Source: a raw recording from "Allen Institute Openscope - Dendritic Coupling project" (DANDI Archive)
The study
Awake head-fixed mice, free to run on a wheel, are habituated to Gabor-patch sequences and natural movies, whose patterns are violated in later sessions. A dual-beam two-photon mesoscope records two depths of a visual cortical area at once, to study coupling between apical dendrites and cell bodies.

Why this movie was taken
It is one recording of many in the collection, not chosen for what it shows, and may be uneventful. Male mouse 631188 (Rbp4-Cre;Camk2a-tTA;Ai93, 150 days old), anteromedial visual area; GCaMP6f in layer 5 pyramidal neurons (brighter when calcium rises). Left panel: nominal depth 20 µm, aimed at apical dendrites; right: 300 µm, aimed at cell bodies. A bright cell can ghost at the same spot in the other panel (crosstalk). Clip 0 to 44.41 s, 160 frames, each averaging 3 raw frames (10.7 Hz), so brief events are blurred. Motion-corrected and denoised by the authors; fixed contrast set separately per panel, gamma 0.7. Scale not recorded. Gabor sequences run throughout, repeating every 1.5 s (four 0.3 s images, then 0.3 s blank); pattern-violating sequences at 7.8–13.5 and 34.9–37.6 s. Recorded mean running speed is 0 throughout.

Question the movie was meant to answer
Does activity in the dendritic and somatic planes, and its coupling, differ between regular and pattern-violating sequences?

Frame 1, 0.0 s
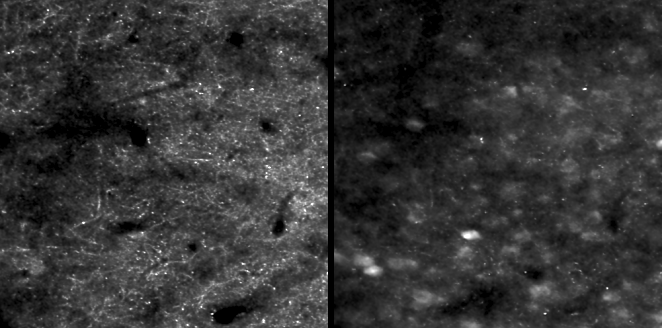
Layer 5 pyramidal neurons span the cortex: their cell bodies sit deep, and each sends an apical dendrite up to a branched tuft in layer 1. Somata and basal dendrites receive much of the local and feedforward drive, while tufts receive many long-range, feedback-type inputs. In other work, back-propagating spikes and dendritic calcium spikes link the two compartments. Here GCaMP6f reports calcium in both while a stationary mouse views repeating Gabor sequences; the test is whether pattern violations, the first at 7.8 s, change activity in either plane or its coupling.

In the superficial plane, labelled processes form a dense mesh of thin segments and bright puncta, probably dendritic branches, spines and some axons, interrupted by unlabelled blood vessels. Single branches cannot be assigned to particular somata. In the deeper plane, most somata are dim, and a few are much brighter, notably one below the middle and a pair near the lower left edge. This suggests sparse elevated calcium, although one frame cannot separate recent spiking from high resting calcium or strong indicator expression. The soft patch in the dendritic plane matching that pair's position is probably crosstalk, so it is no evidence of dendritic coupling.

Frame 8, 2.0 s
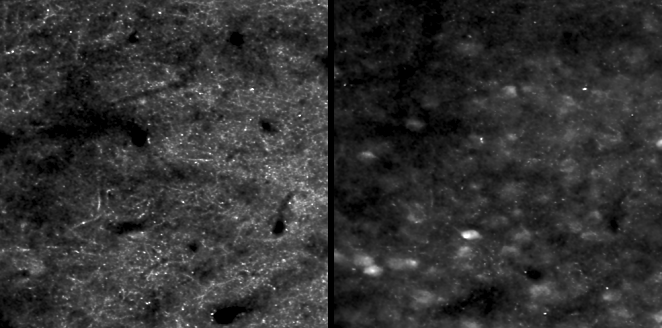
During the regular sequences, a few layer 5 neurons fire briefly and at different times, rather than the population responding together. In the deeper plane, one dim soma right of centre brightens at 0.3 to 0.6 s and a second, higher up, at 0.6 s. Others follow near 1.1 s, and one near the centre peaks around 1.4 s. Most fade within a few hundred milliseconds, consistent with short spike bursts and GCaMP6f decay.

In the dendritic plane, a cluster of puncta and short segments beside the oblique vessel, and a thin segment near the upper edge, brighten at 0.6 s and fade over the next second. This suggests a local synaptic or branch calcium event, or spikes invading a tuft. The timing overlaps somatic activity, but without a traced branch that does not show coupling.

The brightest somata stay steady, so strong expression or high resting calcium now seems likelier than recent spiking.

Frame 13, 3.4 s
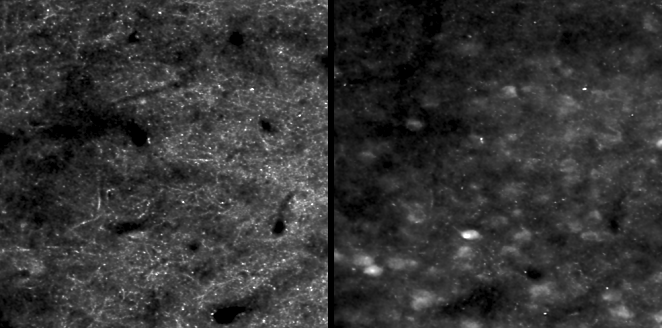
Layer 5 firing stays sparse and staggered, with different neurons active from those in the previous interval. The strongest event is in a deep soma near the lower edge, below and to the right of the bright pair. It is dim through 2.5 s, bright by 2.8 s, and already falling at 3.1 s, though still above its starting level at 3.4 s. This fast rise and slower fall fits a short spike burst followed by calcium clearance and GCaMP6f decay. Earlier, a soma at the left edge beside the pair brightens around 2.2 to 2.5 s, while its neighbour to the right of the pair and another soma higher on the left fade from activity already present at 2.0 s.

The dendritic plane shows no comparably clear event. The active neuron's tuft may lie outside this thin plane, or the burst may not have raised tuft calcium detectably. One burst cannot show locking to a particular Gabor image.

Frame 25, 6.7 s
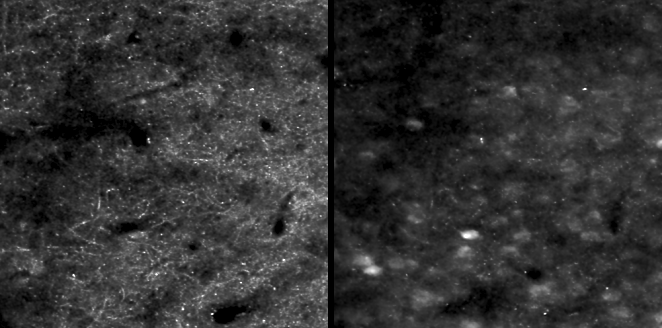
Layer 5 neurons still fire in isolated, staggered events, completing a baseline before the first pattern violation. In the deeper plane, the soma just right of the brightest cell flares at 3.9 s and is back near rest by 4.5 s. The soma high and right of centre is still quiet at 4.5 s, jumps to its peak by 4.7 s and then dims stepwise, reaching its starting level by 6.7 s. Its peak is about twice as large and its tail longer, which probably reflects more spikes. The two events are about 0.8 s apart and fall at different phases of the 1.5 s sequence, the first among the images and the second around the end of a blank. Two somata at the right edge follow with smaller rises at 5.9 to 6.1 s.

In the dendritic plane, a short segment beside the lower-left vessel brightens at 4.5 s and another near the upper-right vessel peaks at 5.0 s; both are brief and local. The second overlaps the large somatic event but peaks slightly later and lies well to its side, arguing against crosstalk. Without a traced branch, chance overlap is as plausible as coupling.

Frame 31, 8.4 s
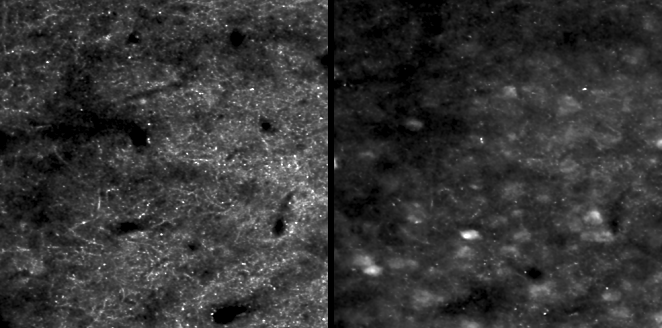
The clearest dendritic event so far comes before the violation. Around 7.3 s, thin branches on both sides of the lower-left vessel brighten together, with further segments near the lower edge and at the tip of the right-hand vessel. They are already rising at 7.0 s and have mostly faded by 7.5 s. Such widespread synchrony suggests calcium entry throughout one or more tufts, from back-propagating spikes or a dendritic calcium spike, rather than input to a single branch. A rounded soma just below the bright pair brightens at 7.3 s too and fades more slowly. Its centre has almost no superficial counterpart, so crosstalk does not explain it, and it is a good candidate parent. In mouse V1, sibling tuft branches are strongly correlated and almost every tuft event also appears in the soma (PMC6974354).

After the violating sequences begin at 7.8 s, a soma cut by the left edge rises from 8.1 s, and two neighbours beside the right-hand vessel brighten sharply by 8.4 s, consistent with near-simultaneous spiking. Superficial puncta above that vessel also brighten; matching deep puncta are probably crosstalk. In related work the unexpected image comes fourth (PMC10860604), here about 8.7 s, so these rises may precede the violation itself.

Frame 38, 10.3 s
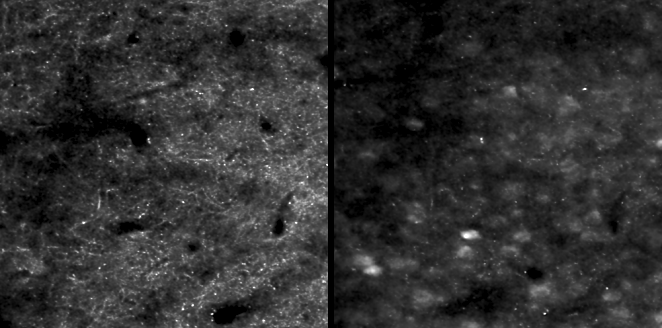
Layer 5 activity passes through several neurons early in the violation block, then subsides. The two somata beside the right-hand vessel stay bright through 8.7 s, dim by 8.9 s and are close to their earlier level by 9.5 s. The cell just below the brightest soma brightens at 8.7 to 8.9 s, and one beneath the deep vessel at 8.9 s. Both then decay, as expected after short spike bursts. The second violating sequence starts near 9.3 s, yet the vessel-side cells do not brighten again at its matching phase (9.8 to 10.3 s). That weakens a fixed response to every such sequence, although adaptation or trial-to-trial variability could explain it.

In the dendritic plane, puncta above the right-hand vessel fade through 8.9 s. Around 9.5 s, branches on both sides of the lower-left vessel that fired at 7.3 s brighten again, faintly, and fade by about 10 s. The soma just below the bright pair, which rose with them before, also rises again at 9.5 to 9.8 s, at about a third of its earlier size. A large joint event followed by a small joint one strengthens this pairing of cell and tuft, though no connecting dendrite is traced.

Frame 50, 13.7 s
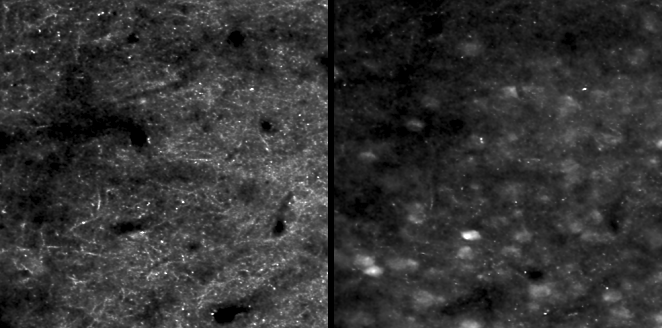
Several layer 5 neurons become active together, then a few dendritic branches fire before the violation block ends at 13.5 s. By 10.9 s, the soma to the right of the bright pair, one left of the right-hand vessel, one near the top and others at the right edge have all brightened. The cell beside the pair stays bright at 11.5 s, when another soma higher on the right joins, and most fade by 12.0 s. One upper-left soma flares at 12.6 s and is dim by 13.1 s.

The third violating sequence starts near 10.8 s; a right-edge cell is already rising at 10.6 s, but most jump by 10.9 s, around the first image. The two vessel-side cells active at 8.4 s stay quiet, so a different neighbour is firing, and the cell beside the pair was also active during regular sequences, weakening a violation-specific reading.

At 12.8 s, two lower-left dendritic segments and a thinner vertical branch near the left edge brighten sharply together and fade over about half a second. A slow shift in overall brightness, probably focal, runs through this stretch, but it cannot produce such a brief, local rise. Calcium entry into one tuft, or part of one, is likelier.

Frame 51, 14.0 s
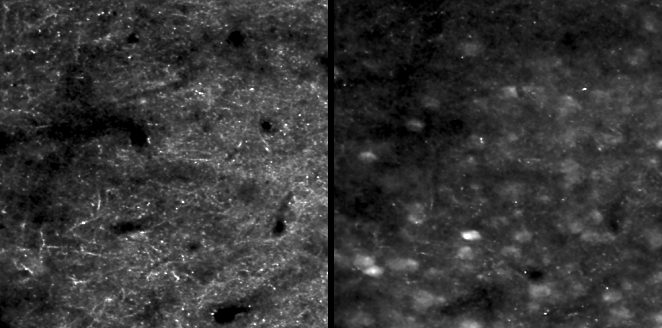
Layer 5 dendrites begin a widespread calcium event just after the violation block ends. Between 13.7 and 14.0 s, thin branches left of the lower-left vessel and below it brighten together, including forked segments near the left edge. Vessel outlines barely change, so a focal shift does not explain this step. Three of these branches fired by themselves at 12.8 s; others now join, so more than one tuft may be involved. The spread probably reflects back-propagating spikes or a dendritic calcium spike, although clustered synaptic input remains possible.

In the deeper plane, a soma near the left edge, well above the bright pair, brightens modestly, and one at the right edge begins to rise. Either could have spiked with the dendrites, but no traced branch links them. Faint branch-like traces at matching deep positions are probably crosstalk.

Blank screen ran from 13.5 to about 13.8 s, so the event starts near the return of regular sequences. The 7.3 s event came later in its sequence, which weakens any fixed stimulus phase and shows such events need no ongoing violation.

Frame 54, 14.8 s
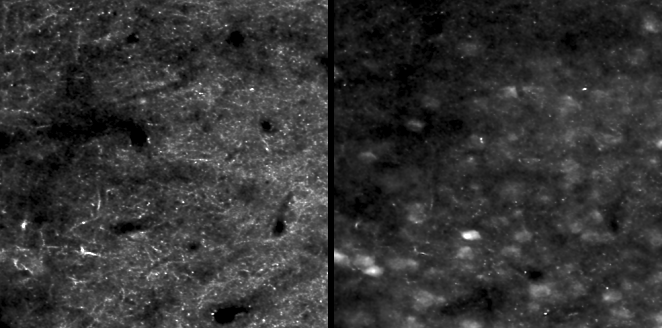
The dendritic event was still building at 14.0 s, and its branches now separate into two time courses. Many, including the forked branch, the lower segments and others near the upper-right vessel, peak at 14.2 s; most have lost about half or more of their rise by 14.5 s. A spot near the left edge and a thick branch left of the vessel instead keep rising, peak at 14.5 s and are still well raised at 14.8 s. The thick branch hardly took part at 12.8 s, when its neighbours fired. This suggests more than one tuft, or branches receiving later calcium entry.

In the deeper plane, the left-edge soma beside the bright pair rises from 14.2 to 14.5 s and remains bright at 14.8 s, matching the later branches. Its broad shape argues against a dendritic ghost, unlike the branch-shaped deep traces. Yet it rose almost as much at 2.2 s with no response in these branches, so it is either not their parent or not every burst reaches the tuft. A right-edge soma peaks at 14.2 s with the earlier branches, but it too has fired without them. The higher left soma dims as the dendrites peak, and one near the upper right corner brightens only by 14.8 s.

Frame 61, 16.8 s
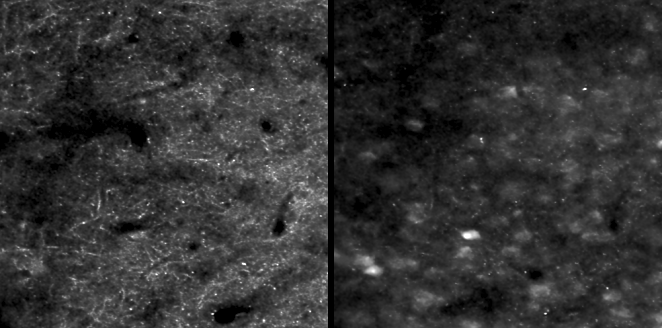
The large dendritic event ends, and a second, smaller group of branches fires about a second later. The persistent spot near the left edge and the thick branch left of the lower-left vessel dim sharply by 15.1 s and are near baseline by 15.4 to 15.6 s. The left-edge soma falls more slowly, reaching about half its peak by 15.6 s and a third by 16.2 s. Faster dendritic decay would be expected if thin branches clear calcium sooner than a large cell body, so a shared event remains possible, but one overlapping episode does not show coupling. The branch-shaped deep traces fade in step with the dendrites, strengthening the crosstalk reading.

By 15.9 s, three separate segments near the upper left corner brighten together, then halve by 16.2 s. Their synchrony suggests one tuft, and the violation block is more than two seconds past. No deep soma follows the same course, so the parent may lie outside the plane.

A soma high and just right of centre brightens from 15.9 s, peaks at 16.2 s and is mostly dim by 16.8 s, probably after a short spike burst. It peaks after the upper-left branches and lies far from them, so they are weak evidence of coupling.

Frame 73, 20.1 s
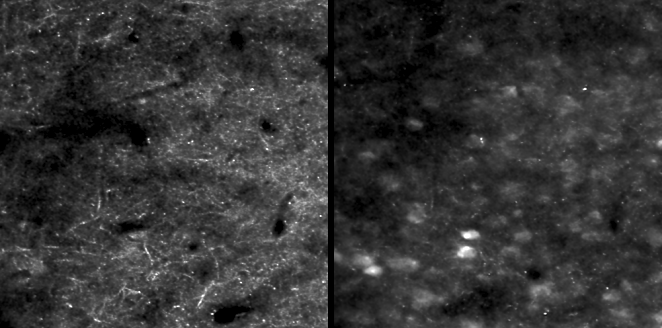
A brief local dendritic event is followed by a quieter stretch, and then a few deep cells and several branches become active together. At 17.0 to 17.3 s, short segments along the left edge, high up, brighten together, and by 17.3 s a group of puncta on the right joins. Deep somata on the right and near the left edge rise modestly at 17.3 to 17.6 s, and the left-edge cell beside the bright pair rises at about 19.0 s. The soma just below the brightest cell rises slightly by 19.6 s and strongly by 20.1 s, probably as spiking builds. The soma right of the bright pair and a dimmer one higher on the left also gain calcium by 20.1 s.

In the dendritic plane, a branch below the lower-left vessel, forked segments further down and a segment beside the bottom vessel brighten by 20.1 s. The first branch nearly overlies the active soma but is thin and slightly offset; the others lie well away, so somatic crosstalk cannot explain them all. Shared spiking or dendritic calcium entry is plausible, but no branch is traced to a soma.

The strongly active soma also fired at 8.7 to 8.9 s, so its activity is not violation-specific. The dendritic event begins about 0.3 s into a regular sequence, but the soma's rise started earlier, around the blank.

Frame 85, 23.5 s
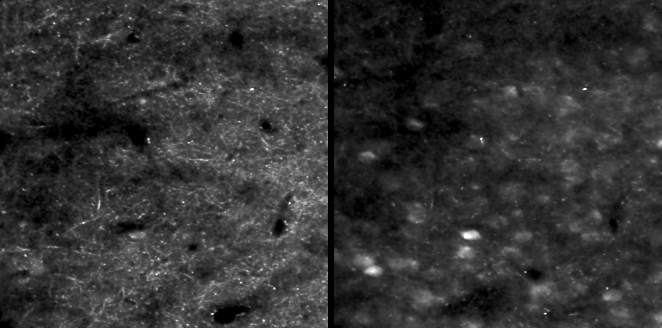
A deep neuron and a set of superficial branches reach their calcium peak together at 20.4 s, giving another good candidate for coupling, still untraced. The soma just below the brightest cell clips the display, then declines slowly, to about half its peak by 21.5 s. Branches below the lower-left vessel, forked segments, a curved branch and the segment beside the bottom vessel also peak at 20.4 s but mostly fade by 20.9 s. Spikes invading a tuft, perhaps with a dendritic calcium spike, could produce both. The soft superficial patch at the soma's position is probably crosstalk; the thin, offset branches are not so easily explained that way. The same soma's smaller burst at 8.9 s left those branches dark, as expected if weak bursts fail to invade the tuft; in mouse V1 about 40% of somatic events fade before the tuft (PMC6974354).

Two right-edge somata, one near the top and the cell right of the bright pair also peak at 20.4 s, so other parents remain possible. Two adjacent somata right of centre then fire in turn, at 21.5 and 21.8 s, while one toward the left edge fires at 21.8 s and again at 23.2 s. With only regular sequences shown, joint somatic and dendritic activity evidently needs no pattern violation.

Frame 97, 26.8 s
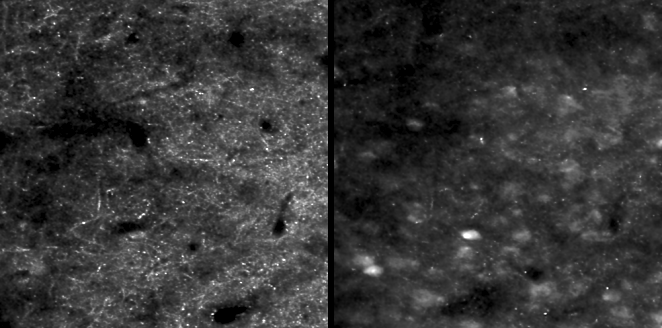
Layer 5 cell bodies stay mostly quiet for about three seconds of regular sequences, while calcium rises locally in a few superficial processes. The left-side soma that fired at 23.2 s is dim by 23.7 s, and no other deep neuron flares strongly through 26.3 s.

In the dendritic plane, a short segment near the lower left corner starts to rise at 24.0 s, peaks at 24.3 s and is nearly gone by 25.1 s. A row of puncta just above the lower-left vessel then appears at 25.1 s, holds a plateau from 25.4 to 26.3 s and is at half that level by 26.8 s. This beaded, confined and sustained pattern could be clustered input to spines on one branch, or boutons along an active layer 5 axon. It looks unlike the brief multi-branch events, and the absence of a clear somatic partner fits a local process. Faint matching deep puncta are probably crosstalk.

By 26.8 s, diffuse deep signal rises toward the upper right, with a right-edge soma slightly brighter, perhaps from neuropil and out-of-focus cells becoming active together.

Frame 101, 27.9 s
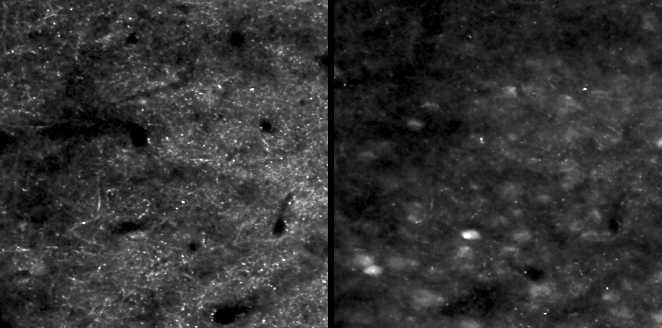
Layer 5 calcium falls back toward baseline, and no strong somatic burst or widespread dendritic event follows. The diffuse deep signal toward the upper right, and several dim somata within it, hold through 27.1 s, drop by 27.4 s and then ease slowly to 27.9 s while the brightest somata stay steady. A shared rise across neuropil and out-of-focus cells, followed by calcium clearance and indicator decay, would fit. The signal stays up into the blank at about 27.0 to 27.3 s and has already fallen as the next regular sequence begins, so this onset brings no visible population response by 27.9 s.

In the dendritic plane, the row of puncta above the lower-left vessel fades gradually through about 27.7 s and is gone by 27.9 s. A single punctum toward the upper right becomes bright by 27.7 s, perhaps a spine or bouton. High on the left, a dim soma just above a steadier one rises slightly by 27.9 s, too weakly to call a burst. None of this suggests coupling.

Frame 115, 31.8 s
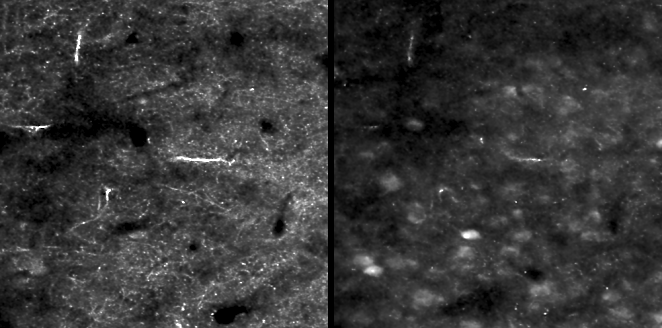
A layer 5 dendritic tuft probably undergoes a large, abrupt calcium event. Several separate branches stay faint through 31.3 s, are nearly halfway up by 31.6 s and are very bright together at 31.8 s: one near the upper left, one at the left edge beside the large vessel, one to that vessel's right and a short one above the lower-left vessel. They lie around a common territory and rise in the same steps, so they could belong to one tuft joined outside the plane; in mouse V1, sibling tuft branches are strongly correlated (PMC6974354). Such a fast rise across branches favours a dendritic calcium spike or invading spike burst over separate synaptic inputs. Spots beside the bottom vessel also peak, perhaps a separate process.

Thin deep traces repeat the branch shapes and are crosstalk, but a rounded soma on the left rises in the same steps at 31.6 and 31.8 s and has no superficial match. It is a good candidate parent, still untraced. The rise starts by 31.6 s, during the blank and before the next violation block, so no image in the new sequence triggered it. Earlier, a soma high and right of centre flares at 30.2 to 30.4 s, and two others follow at 30.7 s.

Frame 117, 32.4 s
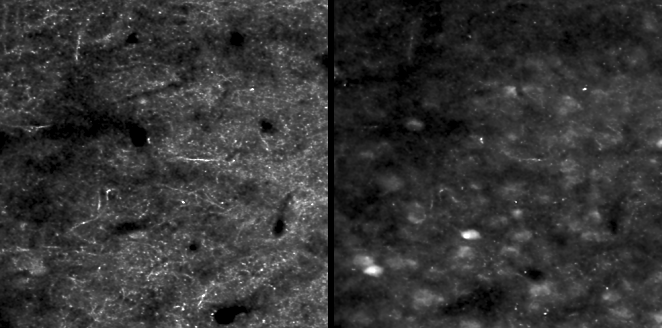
The layer 5 dendritic event ends almost as abruptly as it began. All four superficial branches are dimmer by 32.1 s and reduced to thin, faint lines by 32.4 s. Their shared decline is what one brief calcium influx, followed by clearance and GCaMP6f decay, should leave, and it strengthens the idea of a single tuft. The branch-shaped deep traces fade with them, as crosstalk would.

The rounded left-side soma also dims by 32.1 s and is at about a third of its peak by 32.4 s. Both its rise and its fall overlap the dendrites', which supports it as a candidate parent, although no connecting dendrite is seen and a shared input could activate separate cells. The decay runs into the early images of a regular sequence, so no violation was needed.

A small soma above and right of the brightest cell flares separately at 32.1 s and is half faded by 32.4 s. Segments beside the bottom vessel brighten at 32.1 to 32.4 s as well. They also fired at 20.4 s, together with the cell just below the brightest soma, but that cell stays at rest now, so these segments can be active without it. Local input, or a different parent cell, would explain that.

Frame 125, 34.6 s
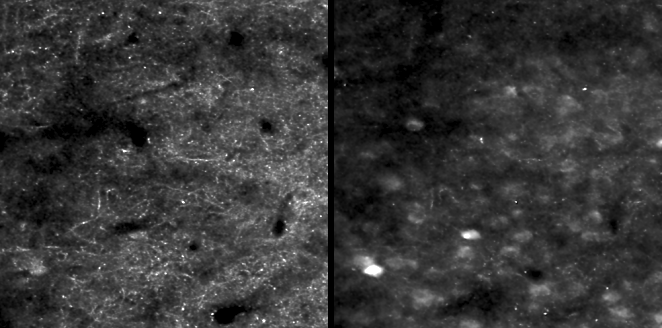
A layer 5 neuron that had looked nearly steady gains calcium sharply just before the second violation block. The lower, brighter soma of the pair near the lower left edge dips after a small rise at 32.7 s, stays lower through 33.8 s, then is much brighter by 34.4 s and still high at 34.6 s. This probably reflects a spike burst on top of strong expression or high resting calcium, so my earlier reading of these somata as steady needs qualifying: this one still responds. The neighbouring central bright soma barely changes, arguing against a shared brightness shift.

The soft superficial patch at the same position brightens at 34.4 s too, as crosstalk would. A short dendritic segment just below the large vessel brightens separately by 34.6 s, after the soma, and shows no link to it. The dendrites active at 31.8 s stay dim.

The burst begins before 34.9 s, so leftover calcium could inflate this cell's apparent violation response.

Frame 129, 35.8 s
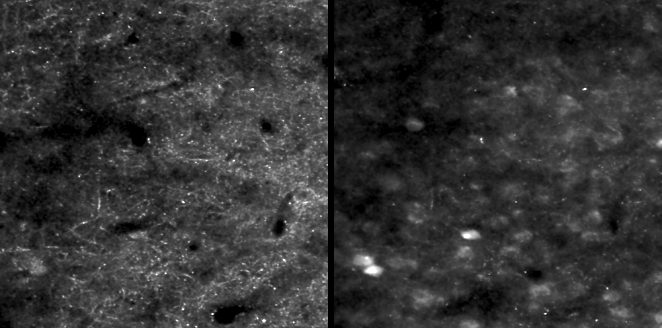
The two neighbouring layer 5 cells of the bright pair fire one after the other as the second violation block begins, alongside several other cells. The lower soma declines steadily from its 34.4 s peak, while the upper one jumps by 34.9 s, peaks near 35.2 s and is declining by 35.5 to 35.8 s. Because one falls as the other rises, light spilling between the touching cells cannot explain it, so the upper soma probably fired its own burst. A few dim somata on the right also brighten at 34.9 s, and one at the bottom edge peaks at 35.2 s.

This cluster coincides with the block's first image. In related experiments using this design, the unexpected image comes fourth (PMC10860604), which here would be only about 35.8 s, so these rises could be ordinary sequence-onset or ongoing activity, but hardly a response to that image.

In the dendritic plane, a segment near the right-hand vessel flares at 34.9 s and fades by 35.5 s, while several separate spots and segments near the lower edge rise at 34.9 and mostly peak by 35.2 s. The timing overlaps several deep cells at once, including the upper soma, so no single pairing stands out and coupling stays unproven.

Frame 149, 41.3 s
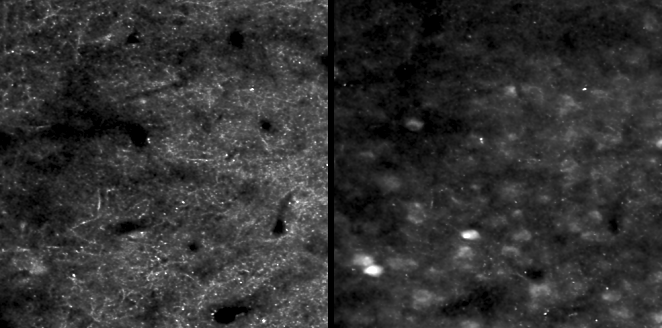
Layer 5 dendrites produce one strong, confined calcium event during the second violation block, then single-cell firing continues into regular sequences. At 36.6 s, a branch near the right edge, beyond the bottom vessel, and nearby puncta are intensely bright; by 37.1 s they are dim. This probably reflects a dendritic spike or invading burst in one branch or a partly captured tuft. A faint deep copy of the branch is crosstalk. The soma high on the left fires earlier, rising at 36.0 and peaking at 36.3 s, so it is an unlikely partner.

A soma above the brightest cell flares at 37.7 s and is nearly gone by 38.5 s. If the fourth image is the unexpected one, the left soma's rise, the branch and this soma follow such images by roughly 0.3, 0.8 and 0.4 s, which allows a violation response but does not establish one.

During regular sequences, the pair's lower soma rises at 38.0 to 38.3 and more strongly at 39.9 s, and the upper one at 41.1 s, so their activity needs no violation. The rounded left-side soma also peaks at 39.9 s, higher than at 31.8 s, yet two of the four branches that fired with it then are only faintly raised and the others stay dark. That weakens it as their parent, unless the earlier event was driven mainly by input to the tuft.

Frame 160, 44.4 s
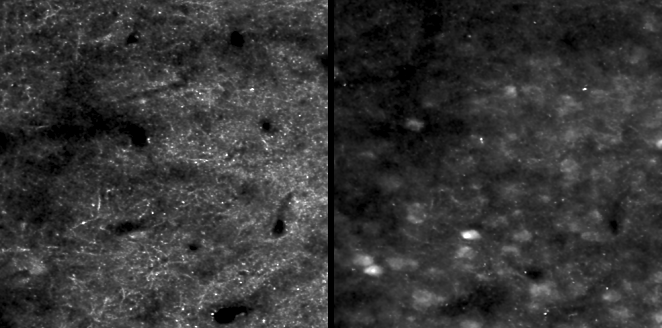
The layer 5 population ends the clip in a quiet stretch of regular sequences, mostly clearing calcium from earlier firing. The lower soma of the bright pair dims gradually from 41.3 to about 42.5 s, then levels off well above its neighbours. That slow return fits calcium clearance and GCaMP6f decay after its 39.9 s burst, over a high resting signal or strong expression. The soma high on the left brightens at 43.6 s, to about half its 36.3 s peak, and is nearly back to rest by 44.4 s, probably after a weaker burst.

The dendritic plane shows no multi-branch event. Slight changes in its vessel outlines at 44.4 s suggest a small focal shift, so the faint differences there are poor evidence of calcium change.

Across the clip, somatic bursts and dendritic events occur in both regular and violating sequences. With few violations and no traced branches, these frames neither establish nor exclude a difference in activity or coupling.

